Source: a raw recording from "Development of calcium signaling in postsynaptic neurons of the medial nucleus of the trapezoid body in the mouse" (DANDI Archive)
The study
The authors image calcium in the medial nucleus of the trapezoid body (MNTB), an auditory brainstem relay of glycinergic neurons each driven by a giant glutamatergic synapse, the calyx of Held. Slices come from mice aged one day to three weeks, spanning hearing onset at about day 12, and receive transmitter receptor agonists or trains of electrical stimuli.

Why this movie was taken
It is one of many recordings collected to compare receptor-driven calcium signals across ages, and was not chosen for what it shows. Here AMPA, an agonist of AMPA-type glutamate receptors, is applied to a slice from a male mouse at postnatal day 21. Widefield fluorescence of GCaMP, brighter when calcium rises. Left: fluorescence, uncorrected for bleaching. Right: dF/F against the first 40 s, roughly bleach-corrected; dark grey is no change, black -6.3%, white +18.9%. Paired light and dark edges there suggest movement, slowly darkening cells may be bleaching, and bands or uniform shifts may be optical. 100 frames, about 6 s apart (every second raw frame), 0 to 594.9 s; pixels binned 4x4, no motion correction. Drug timing, dose and spatial scale are not recorded.

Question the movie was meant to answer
Does fluorescence change in cells of this slice during the AMPA recording, and if so when, where and in which direction?

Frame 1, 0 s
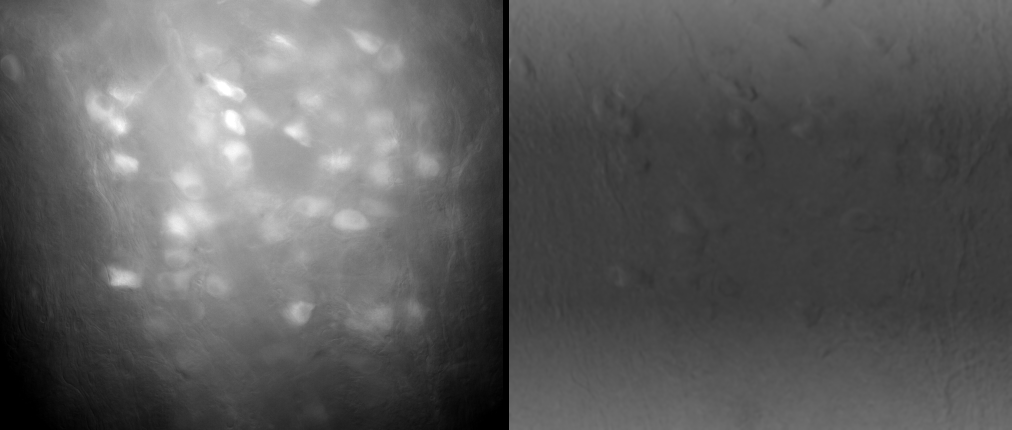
This slice holds the MNTB of a three-week-old mouse, about nine days past hearing onset, when its relay synapses are close to mature. Each principal neuron is a compact, glycinergic cell whose soma is normally gripped by one calyx of Held. Glutamate from the calyx opens fast AMPA receptors, and the neuron fires and delivers precisely timed inhibition to other auditory brainstem nuclei. Calcium can enter through voltage-gated channels opened by the depolarization, and through any AMPA receptors lacking GluA2. Pumps, exchangers, stores and buffers then bring it back down. Applied AMPA bypasses transmitter release and acts directly on receptors, so it asks how much calcium these neurons still admit at this age, though receptor desensitization could limit the answer.

For now the neurons appear to be at rest. A few dozen GCaMP-bearing somata, rounded to elongated, stand out from diffuse neuropil and out-of-focus glow. Their unequal brightness probably reflects expression and depth as much as resting calcium, so a bright cell is not necessarily an active one. In dF/F no soma shows a clear rise: only faint, edge-like traces mark the cells, suggesting slight tissue displacement, and the broad pale bands ignore cell boundaries, so they are probably optical.

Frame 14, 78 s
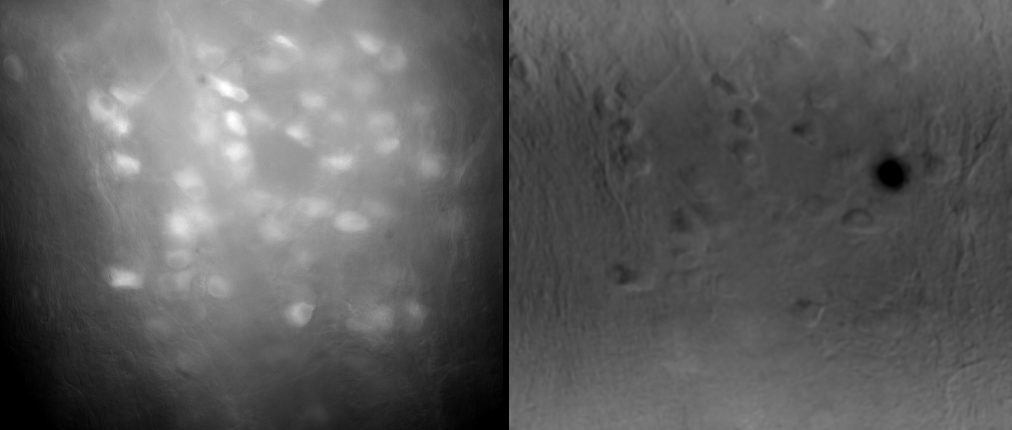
One neuron abruptly loses GCaMP fluorescence while the rest of the population shows no clear calcium response. This blurred, deeper-looking soma, near the margin of the cell field, keeps a steady brightness and outline through 48 s. About half of its signal above the surrounding tissue has gone by 54 s, its core reaches the dF/F floor around 60-66 s, and it stays there. Its soft glow has nearly vanished from the fluorescence image too. That loss is too local and too fast for ordinary bleaching, and a shift of the tissue would leave a paired light edge.

Perhaps its membrane failed and cytosolic indicator leaked out, as can happen to stressed cells in slices. Alternatively, a neuron with raised resting calcium cleared it. No rise or swelling is seen beforehand, so an AMPA-driven calcium load is not supported, and the drug may not have arrived yet.

Other somata carry mostly strengthening dark and light edges, consistent with progressive slice drift, with perhaps some bleaching.

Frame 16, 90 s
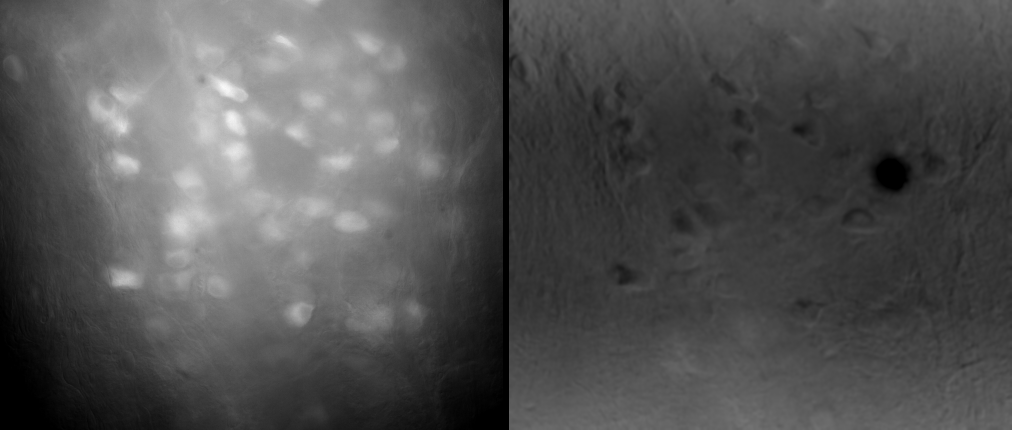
The single dimmed neuron has not recovered, and no other soma shows a convincing calcium rise, so the population still gives no sign of an AMPA response. The neuron has now stayed below the dF/F floor since 66 s. That persistence fits indicator lost from a failing cell somewhat better than a brief dip in calcium, but a lasting return to low resting calcium would look the same.

Its dark area widens slightly by 90 s. The surrounding tissue darkens over the same 12 s, which pushes more of the blurred rim past the floor, so this need not mean that the loss is spreading to neighbours. Because the broader darkening crosses somata and neuropil alike, it is probably optical or residual bleaching rather than a shared fall in calcium. Neighbouring somata keep their earlier edge patterns, with little further displacement. Either AMPA has not reached these cells, or they are admitting too little calcium to detect.

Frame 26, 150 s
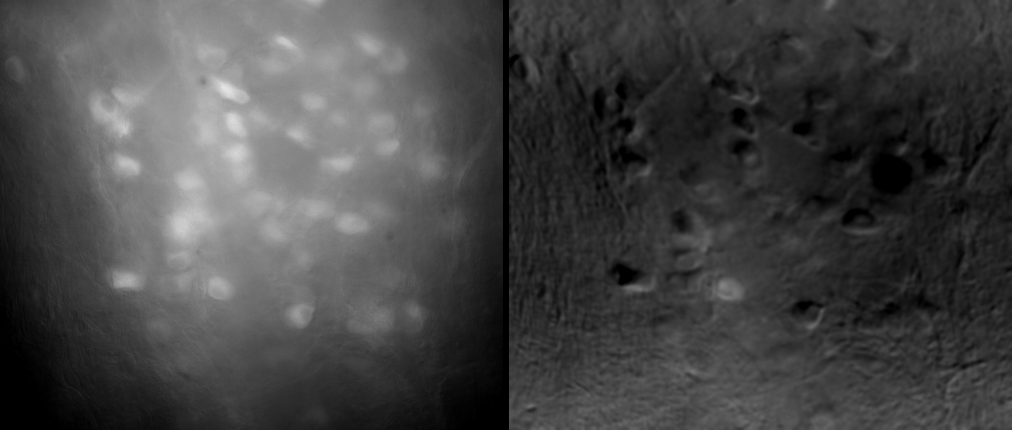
A single, previously faint neuron near the edge of the cell field now raises its calcium, the first convincing increase in this slice. Its GCaMP signal is barely above its earlier level at 102-108 s, clear by 120 s and strongest around 132-138 s. The rise fills the soma without a matching dark edge, and the cell also brightens in raw fluorescence, so drift alone is a poor explanation. By 150 s it has lost slightly more signal than the tissue around it, roughly a sixth of its gain, so it may be starting to recover.

A climb over tens of seconds suggests sustained entry or slow clearance rather than one brief burst of firing. AMPA could be depolarizing this cell and opening calcium channels, but with its neighbours not joining in, spontaneous activity or failing calcium control in a stressed cell is equally plausible.

The earlier dimmed neuron stays dark. Elsewhere, dark-light pairs sharpen, especially by 150 s, consistent with further tissue or focus shift rather than widespread calcium loss.

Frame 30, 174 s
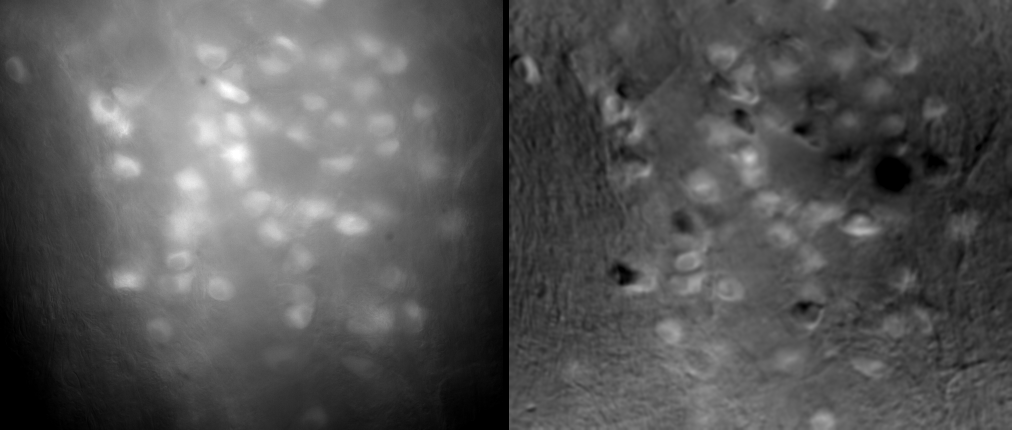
Calcium now rises in many MNTB neurons almost together, the first population response and probably the arrival of AMPA. Little changes through 162 s. At 168 s somata in the central and lower parts of the cell field begin to brighten, and by 174 s about forty cells across the field have joined, some previously too faint to see in raw fluorescence. They gain typically 2-3%, and up to 5%, over the tissue around them, so neither drift nor an optical shift explains the rise. A diffuse glow rises too and may include neuropil and out-of-focus cells.

AMPA probably depolarizes the neurons and opens voltage-gated calcium channels, perhaps with entry through receptors lacking GluA2, since GluA1 and GluA4 are the main subunits described at the calyx synapse (PMC9200272). Desensitization evidently does not silence the response. Most cells reach half their gain within about 6 s of each other, with little order across the field, so drug spread and differing sensitivity cannot be separated; relay through these glycinergic cells is less likely.

The earlier lone riser does not join: its own signal continues to fall, so its event was probably separate. The dimmed neuron stays dark, favouring lost indicator. Several initially bright somata with dark patches also gain nothing beyond their surroundings, even when followed through the drift, while others just as bright respond strongly.

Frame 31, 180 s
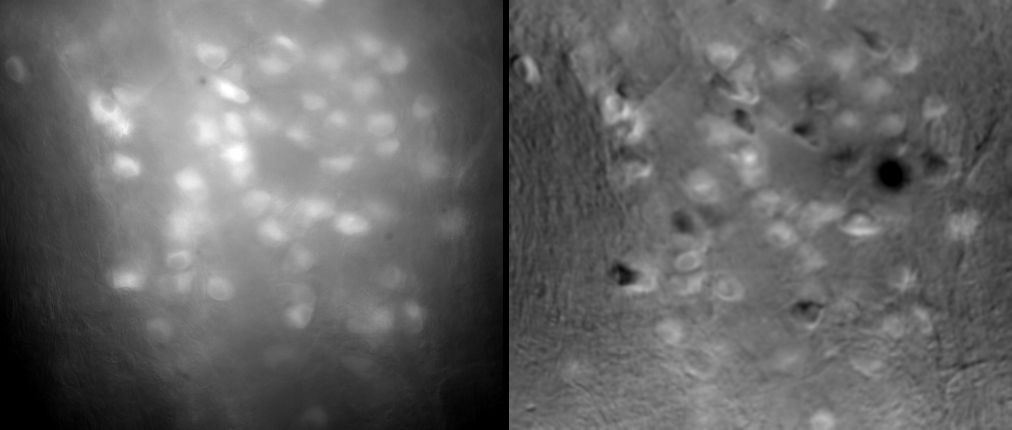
The neurons' calcium response is at its peak and recruitment is essentially complete. Nearly all responding somata stand out most at 174 or 180 s. Those near one edge of the field, including a soma that was faint at 174 s against dark tissue, add only a little to a rise they had largely made by then. Several of the strongest central cells have already lost a fifth to a third of their excess over the surrounding tissue, although their raw brightness still climbs slightly because the whole field is brightening.

The edge cells reach half their gain only a couple of seconds after the central ones, which is finer than the frame interval can establish. It would fit AMPA spreading through the slice, weaker receptor drive or stronger buffering. The early fall in the strongest responders suggests that clearance is already overtaking entry there, perhaps as AMPA receptors desensitize or calcium channels inactivate. The shared glow could be out-of-focus neurons and neuropil responding, or another optical shift.

The dimmed neuron's dark area shrinks, but its core stays below the floor: the brighter surroundings have lifted its blurred rim, so this is not recovery.

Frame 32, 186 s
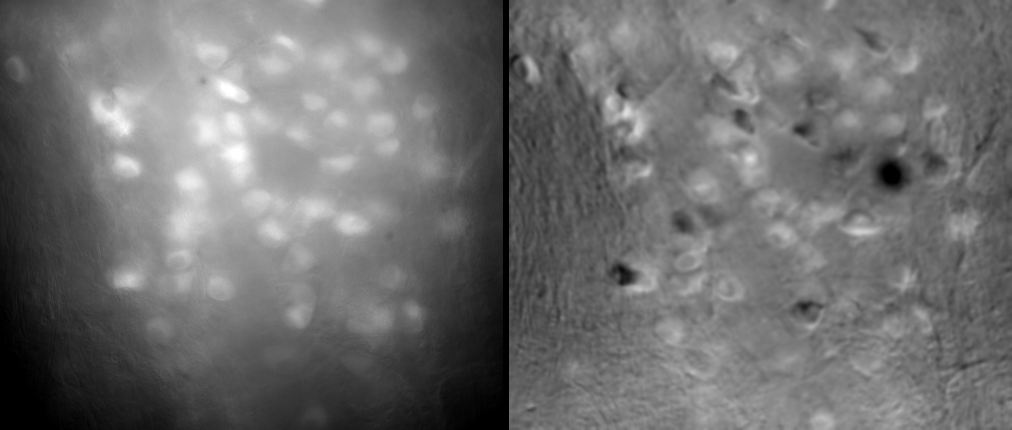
The neurons' own calcium signal is now past its peak. No further cells clearly join, and the typical responding soma has lost about a quarter of its excess over the surrounding tissue since 174 s, the strongest central cells more. Raw somatic brightness stays nearly level only because the tissue between the cells is still brightening. A few somata near the edges of the field hold their gain.

Clearance by extrusion and buffering is probably already ahead of calcium entry in most neurons, perhaps because AMPA receptors and calcium channels are partly desensitized or inactivated while agonist remains. The diffuse brightening extends well beyond the somata. Responding neuropil and deeper cells could supply it, and similar diffuse rises in other AMPA recordings of this dataset make a link to the response plausible, but an optical shift is not excluded.

The dimmed neuron's core remains below the floor, its rim again lifted by the surroundings.

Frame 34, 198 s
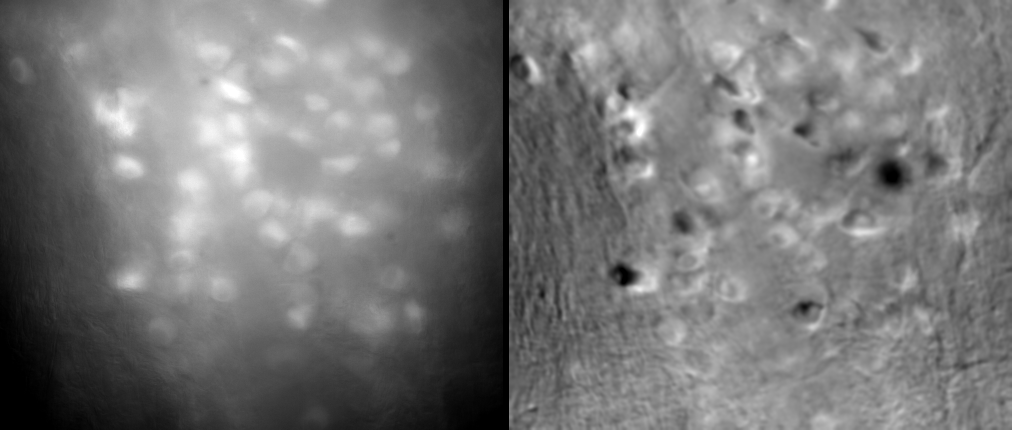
The neurons' calcium response keeps subsiding. Between 186 and 198 s the typical responding soma loses further excess over its surroundings and is down to about half of its peak, roughly 24 s after that peak. The somata above the dimmed neuron and many central and lower cells weaken, leaving mostly ring-like or one-sided edges, while the soma at the field edge and a few others still hold most of their gain.

Extrusion and buffering are outpacing calcium entry in most cells, probably through AMPA receptor desensitization, calcium-channel inactivation or drug washout; these frames cannot separate them. The fall is incomplete, with many cells still above baseline. Part of it may be apparent, since the slice shifts faster in these frames and sharper light-dark pairs appear in the cell group near the fibre-rich tissue.

The tissue between the cells goes on brightening, so the diffuse signal and the somatic one now move in opposite directions. The dimmed neuron neither responded nor recovered, still consistent with lost indicator.

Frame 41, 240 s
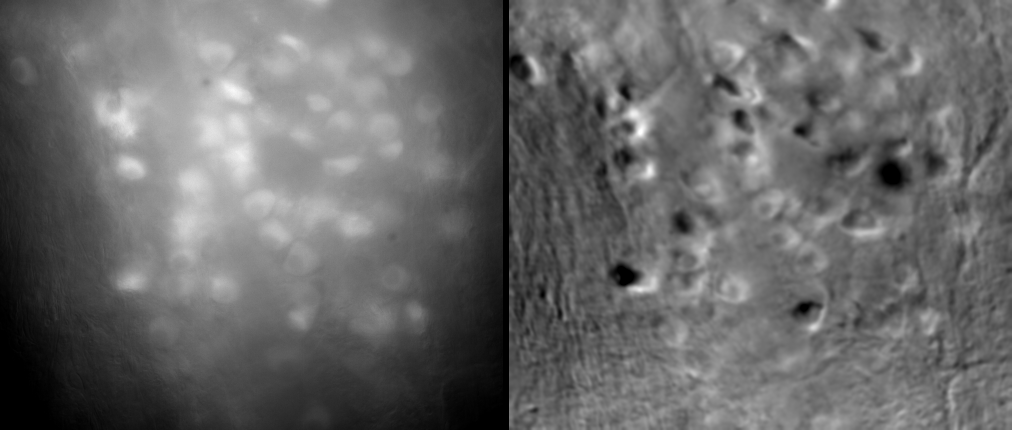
The neurons continue to return toward resting calcium. The typical responding soma has now lost about six-sevenths of its excess over the surrounding tissue. The soma at the field edge is an exception: it still keeps more than half of its gain. The cells above the dimmed neuron and several lower ones lose much of their whole-cell brightening. Most of the rise took about 12 s, but this decline has run for about a minute since the peak. Clearance by pumps and exchangers, opposed by a small residual calcium entry, would produce such a slow fall, although lingering AMPA and gradual washout could equally set the pace.

The tissue between the cells darkens too, so part of the apparent fall is shared and may be optical or residual bleaching. Several central cells now show thin rims around a paler interior in raw fluorescence, probably because focus has shifted and GCaMP is sparse in the nucleus; their persistent dF/F rings are therefore weak evidence of raised calcium, and blur probably hastens the apparent loss in others.

The dimmed neuron shows no recovery, and its dark rim widens again only as its surroundings darken.

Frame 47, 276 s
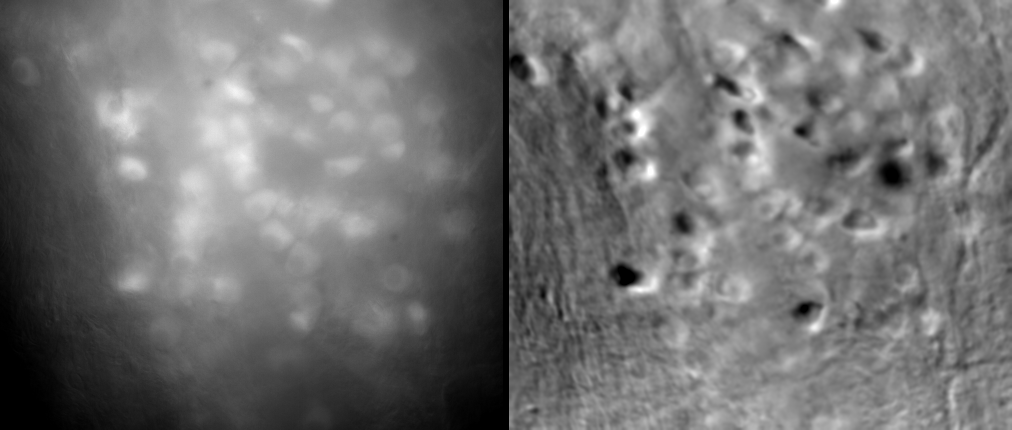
The neurons' decline has slowed almost to a stop, and calcium appears to be settling near rest. Over these 36 s no soma shows a new whole-cell rise. The cells above the failing neuron keep only faint, soft brightening, and the soma at the field edge holds about half of its earlier gain, with little further change. Most of the AMPA-evoked load has therefore probably been cleared, with extrusion now matching whatever small entry remains. If AMPA is still present, desensitized receptors could explain the quiet; if it has washed out, simple recovery would. The frames cannot tell which.

A full return to baseline cannot be confirmed. The remaining signals are mainly rings and light-dark edges, and some central rims soften slightly, which suits a small focus change as well as a last fall in calcium. Small fluctuations shared with the surrounding tissue carry no cell-specific signal.

The dimmed neuron stays below the floor, more than three minutes after its loss, so indicator loss remains the better explanation than a transient calcium dip.

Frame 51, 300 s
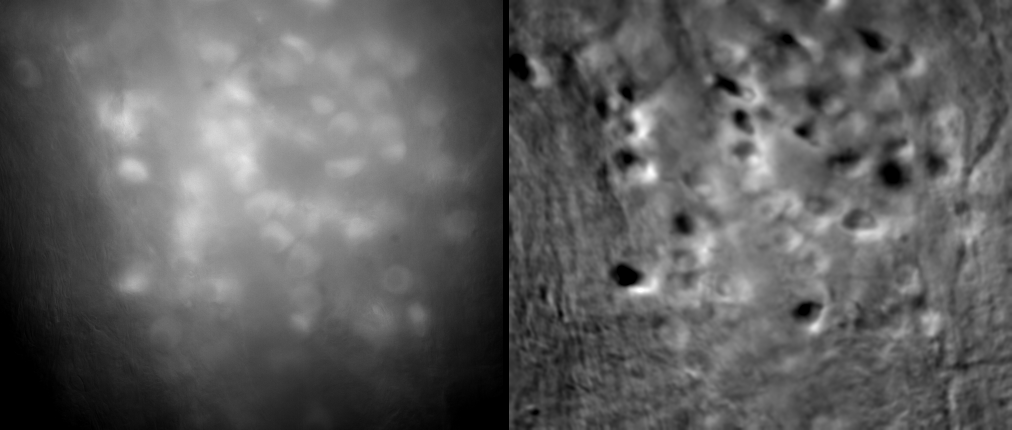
The neurons remain in the quiet phase after their AMPA response. No soma mounts a new calcium rise through 300 s, and the faint brightening left in cells above the dimmed neuron fades only about as much as the tissue around it. That shared darkening is strongest at 300 s along the upper and lower margins of the field, nearly spares the middle, and crosses cells and neuropil alike, so it is probably an optical band rather than a further fall in calcium. Extrusion therefore still seems to match whatever entry remains, with no sign of rebound or repetitive calcium activity.

No second neuron suffers an abrupt, whole-cell loss of GCaMP signal like the earlier one, so the AMPA-evoked load has not visibly caused more cells to fail, although displacement-related dark patches could hide a subtler loss. The original dimmed neuron stays below the floor, and its rim darkens with its surroundings, with no sign of recovery.

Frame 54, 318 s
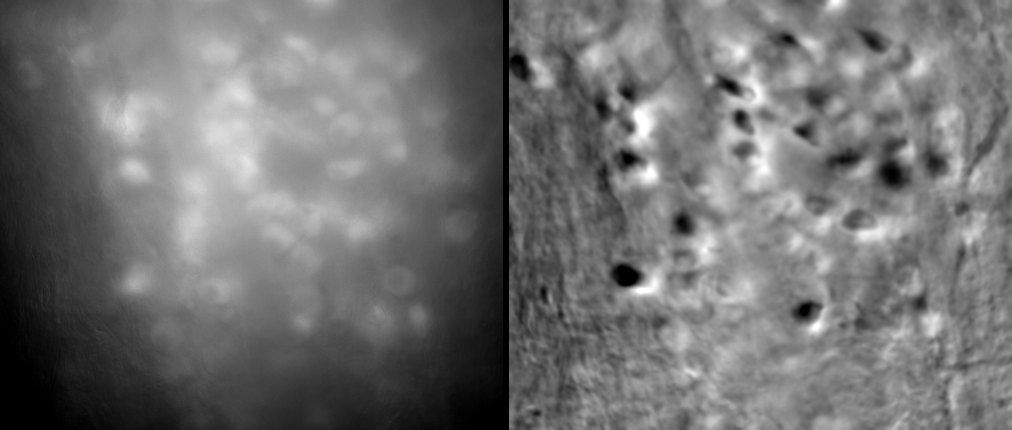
The neurons stay in the quiet phase, with calcium near its post-response level and no new whole-cell rise through 318 s. Somata in the upper field look paler in dF/F from 306 s and again by 318 s, but the tissue between them lightens equally, so they stand out no more than before. A second wave of AMPA-driven entry should favour the GCaMP-bearing somata over the gaps between them, and it does not. The shared darkening at 300 s has therefore reversed within seconds, which supports an optical cause, because neither bleached indicator nor a population's calcium would return that way.

The central cells keep their rings and paired edges, and raw outlines look slightly softer at 318 s, so those rings still track focus and position more than calcium. The dimmed neuron's core remains below the floor; only its blurred rim lightens with its surroundings, so it has not regained signal.

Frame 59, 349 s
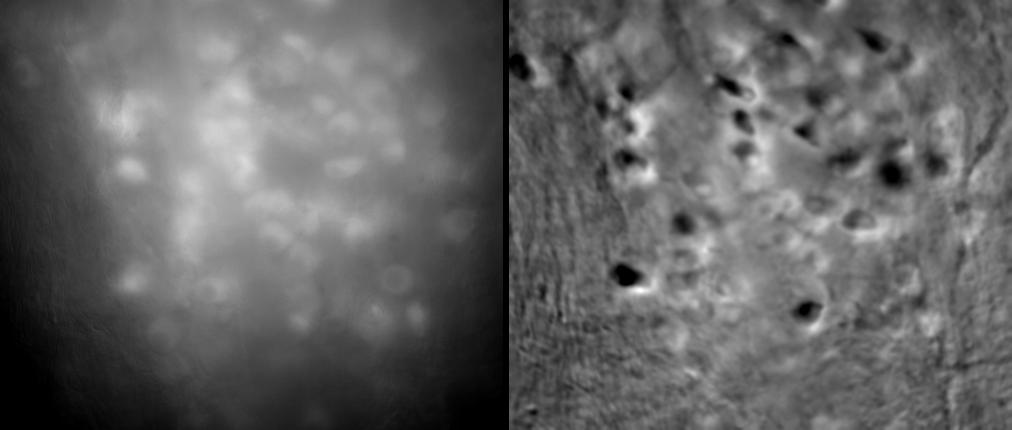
The neurons stay quiet after their AMPA response, with no soma showing a new whole-cell calcium rise through 349 s. The faint residual brightening in the cells above the dimmed neuron persists against its surroundings, so any remaining calcium clearance is too slow to resolve here.

The largest change is a loss of brightness along the light sides of several displaced-looking somata. These sides weaken at 330-337 s, partly regain brightness at 343 s and fade again by 349 s. Some of the paired dark sides also soften at 337 s, which suits small movements of the slice or focus better than individual cells clearing calcium. The last fade comes with darkening of somata, neuropil and fibre-like tissue alike. It is probably optical, since similar shared swings have already reversed.

The dimmed neuron's core remains below the floor, and no other soma shows a comparable abrupt loss. AMPA could still be present with its receptors desensitized, or it could have washed out; this quiet cannot distinguish the two.

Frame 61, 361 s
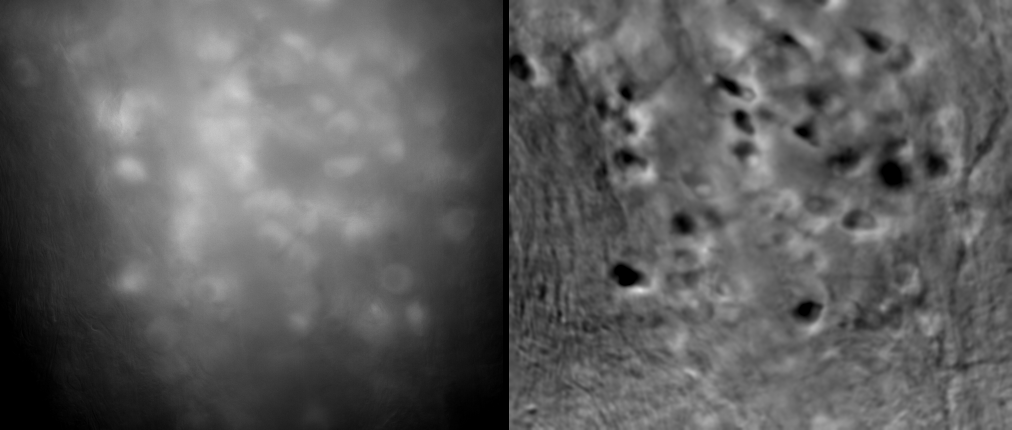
The neurons remain quiet, with no new whole-cell calcium rise and no cell-specific fall through 361 s. Somata, neuropil and the fibre-rich tissue outside the cell group all darken together, mostly between 355 and 361 s, while the faintly bright central cells keep nearly the same contrast with the gaps between them. Calcium extrusion pulling these neurons further toward rest should have reduced that contrast, so the shared loss is probably optical, as in earlier reversible swings, although slow residual bleaching could add to it.

The somata with paired dark and light edges keep their shapes and positions. Their dark sides deepen and light sides dim along with the background, which gives no evidence of calcium leaving those cells. The abruptly dimmed neuron's core stays below the floor, and its blurred rim darkens with its surroundings, so neither recovery nor spreading damage is indicated.

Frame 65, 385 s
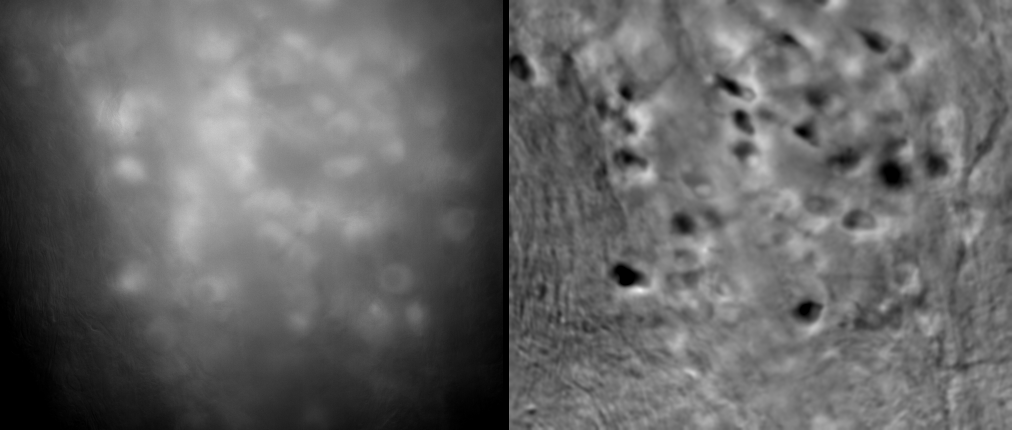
The neurons stay quiet, with no whole-cell calcium rise or fall in any soma between 361 and 385 s. Responding cells, neuropil and the fibre-rich tissue hold nearly the same level through 379 s, then lighten together by 385 s. The pale somata above the dimmed neuron gain little or nothing over the gaps between them, so this is not a second round of AMPA-driven entry. The shared darkening at 361 s has largely reversed, which favours an optical cause and weakens the slow bleaching I allowed as a contributor.

Extrusion probably still balances a small resting entry. The faint residual brightening of some cells could be a slightly raised calcium level or a lasting change of focus.

The abruptly dimmed neuron's core remains below the floor more than five minutes after its loss, and only its blurred rim lightens with the surroundings. That still fits lost indicator, and no other neuron shows a comparable abrupt loss.

